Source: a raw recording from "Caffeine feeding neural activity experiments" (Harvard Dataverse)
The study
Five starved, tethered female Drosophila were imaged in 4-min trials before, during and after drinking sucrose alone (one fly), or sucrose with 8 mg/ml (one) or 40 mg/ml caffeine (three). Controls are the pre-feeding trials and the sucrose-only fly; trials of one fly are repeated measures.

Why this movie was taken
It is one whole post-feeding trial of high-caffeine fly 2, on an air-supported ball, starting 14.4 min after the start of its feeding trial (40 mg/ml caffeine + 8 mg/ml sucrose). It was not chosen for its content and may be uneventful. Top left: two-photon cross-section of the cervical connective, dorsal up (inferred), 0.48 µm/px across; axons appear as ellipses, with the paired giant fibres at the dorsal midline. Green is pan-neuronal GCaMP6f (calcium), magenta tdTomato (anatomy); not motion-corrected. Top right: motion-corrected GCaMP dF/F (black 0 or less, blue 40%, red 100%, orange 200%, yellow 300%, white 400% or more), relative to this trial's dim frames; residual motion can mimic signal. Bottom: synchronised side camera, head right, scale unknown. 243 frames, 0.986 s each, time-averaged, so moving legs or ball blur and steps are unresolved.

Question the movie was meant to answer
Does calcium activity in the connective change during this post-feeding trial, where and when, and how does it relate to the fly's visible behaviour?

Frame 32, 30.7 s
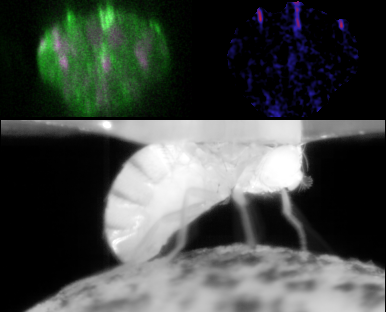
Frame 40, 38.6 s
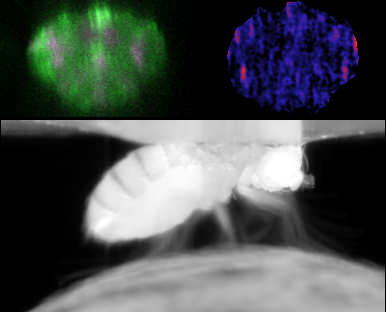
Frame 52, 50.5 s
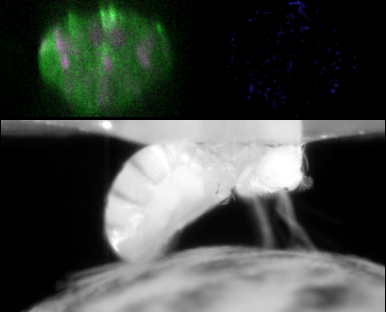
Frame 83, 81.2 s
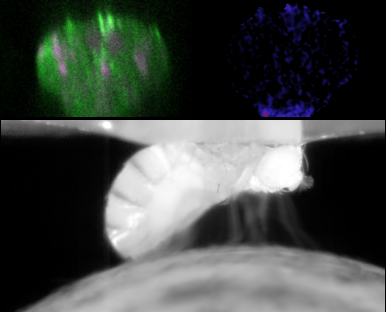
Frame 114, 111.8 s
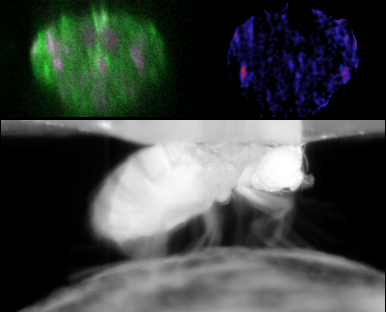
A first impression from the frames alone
Most of the connective stays near baseline while the curled fly moves its legs vigorously. Seen: legs and ball blur with the abdomen on the ball at 50.5, 86.1, 132.6 and 173.2-180.1 s, yet dF/F is close to its level when the fly stands still (0.0, 62.3 s). Similar blur with the abdomen lifted (12.9, 38.6, 197.9 s) goes with strong lateral signals. Known: many ascending axons report behavioural state rather than single-leg movement. Inference: curled leg movement may be run mostly by local nerve-cord circuits, or the brain-cord traffic linked to lifted bouts may be suppressed. The baseline is unlikely to be the whole cause, because still standing with the abdomen lifted is also dim, but a posture-dependent imaging plane could hide axons.

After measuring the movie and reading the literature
Neck axons go quiet during abdominal curls
In all 13 of this fly's longer abdominal curls, nerve fibres along the sides of the neck connective were quieter than when it moved with its abdomen raised, perhaps because curls are a different action such as grooming the rear, although the legs were not tracked and the cause is untested.

Seen. The neck connective carries axons between brain and nerve cord. In this one trial of one fly, 13 of 13 abdominal curls lasting four frames or more have less lateral axon signal than lifted, moving frames, and 12 of 13 have less than half. Matched for ball blur, it is 0.073 curled against 0.413 lifted. Sixteen of 22 peaks drop and the core halves, so 'most of the connective' is fair; a dorsolateral pair does not change.

Could processing make this? Each point averages 16 scans in one plane. Averaging hides stepping and brief events but should not make a difference of this size. F0 comes from dim frames, which may include curls, so a curl value near zero is partly built in, and negative values are clipped. The raw GCaMP/tdTomato ratio does not use F0 and still drops at all four sites; tdTomato images match at 0.992. One site stays above its standing ratio, and right-side tdTomato shifts 14-25%. The reader's example frames are dimmer than the average curl.

Not established first: legs could not be tracked, no pre-feeding trial was available, and my automatic hindleg measure failed to predict the signal in any of five movies. The cause is therefore untested. The reader's premise of similar leg movement is only partly right: ball blur is similar, but legs occupy less of the space under the body (0.58 vs 0.80).

My preferred reading is that the curls are a different behaviour, probably posterior grooming. Within curls, leg occupancy tracks lateral signal in 5 of 5 movies, and other flies can be curled with bright lateral axons. In fly 3, frames with hindlegs behind the abdomen are dimmer (8 vs 17 frames, by eye, not blind), but they are also less curled, so that comparison does not isolate behaviour.

Against it, the curl effect here survives adjustment for occupancy, front-leg extent and blur. Against a general posture rule, the raw effect repeats in 2 of 4 other scorable movies, reverses in one and is absent in one; adjusted, it repeats in 1 of 4 and has the opposite sign in 1. The reversal partly reflects classification, since 6 of the 8 hindleg frames counted as lifted.

Aymanns et al. found about 60% of descending neurons encode walking and none best encode posterior movements, so quiet axons in posterior grooming would be expected. The source links fluctuations to walking and, in the passages read, does not treat curls. What remains new is a description in a few flies, not a mechanism. Local cord control, active suppression and caffeine are all untested.

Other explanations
1. Curl posture or its internal state goes with reduced brain-cord traffic, about 20%. For: sharp switch, and the effect survives adjustment in this fly and fly 3 at 14 min. Against: fly 3 at 5 min has the opposite sign (+0.152, p = 0.005), and fly 1 and the low-caffeine fly show no adjusted effect. Posture alone cannot be a general rule in these flies.

2. Less leg movement overall in curls, about 10%. For: lower leg occupancy, and occupancy tracks lateral signal in 5 of 5 movies; it removes the effect in fly 1. Against: does not remove it here (0.158 vs 0.388 matched).

3. Local nerve-cord control of vigorous curled movement (reader), about 7%. Not excluded, not tested: absence of signal in one plane at 1 Hz is not evidence of local control.

4. Image plane or registration, about 5%. For: about 4 px vertical shift, 14-25% tdTomato difference on the right, lower edge cropped. Against: tdTomato match, ratio, no displaced signal in the lateral zone (0.21 vs 0.61), checks.

5. Caffeine, about 3%: no adequate control to test it.

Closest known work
Nearest, passages read: PMC9605690 (Aymanns et al. 2022). Descending axons imaged in the connective: about 60% encode walking, about 15% head grooming, none best encode front leg rubbing or posterior (hindleg and abdominal) movements; a narrower regression favours walking over posterior movements. Same: connective axons largely not engaged by posterior movement, if curls are that. Differs: descending neurons only, posterior bouts rare, abdominal posture not analysed in the passages read. Left as new here: a pan-neuronal description of repeated curl-linked dimming in individual flies.

PMC10076225 (Chen et al. 2023, passages read): ascending axons report behavioural state; foreleg ANs active in walking, pushing and grooming. Differs: sparse lines; abdominal grooming and hindleg rubbing rare.
PMC6197219 (Chen et al. 2018, passages read): cord and connective imaging in walking and grooming.
PMC9411199 (source, passages read): fluctuations with walking.
PMC6395010 and PMC10495430 (abstracts only): brain activity rises globally in walking but not, or less, in grooming.

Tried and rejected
Withdrawn from my first draft: a dorsal pair that comes on in curls (no difference from lifted movement, p = 0.36 and 0.83); 'same posture' for the fly 3 by-eye comparison (postures differ); 'the core changes little' (it halves).

Two hindleg-behind-abdomen measures failed: the first was contaminated by ball motion, the second does not predict lateral signal in any movie. Front-leg extent alone does not explain this fly (matched 0.086 vs 0.337; also low power, 22 distinct lifted frames). Speed does not predict lateral signal within curls here (0.05). Whole-connective mean is a blunt measure. Stepping and ball direction cannot be recovered from 1 s averages. The sucrose movie has only small posture changes. Each p is from one trial and about 213 shifts, and is not corrected for the number of peaks.

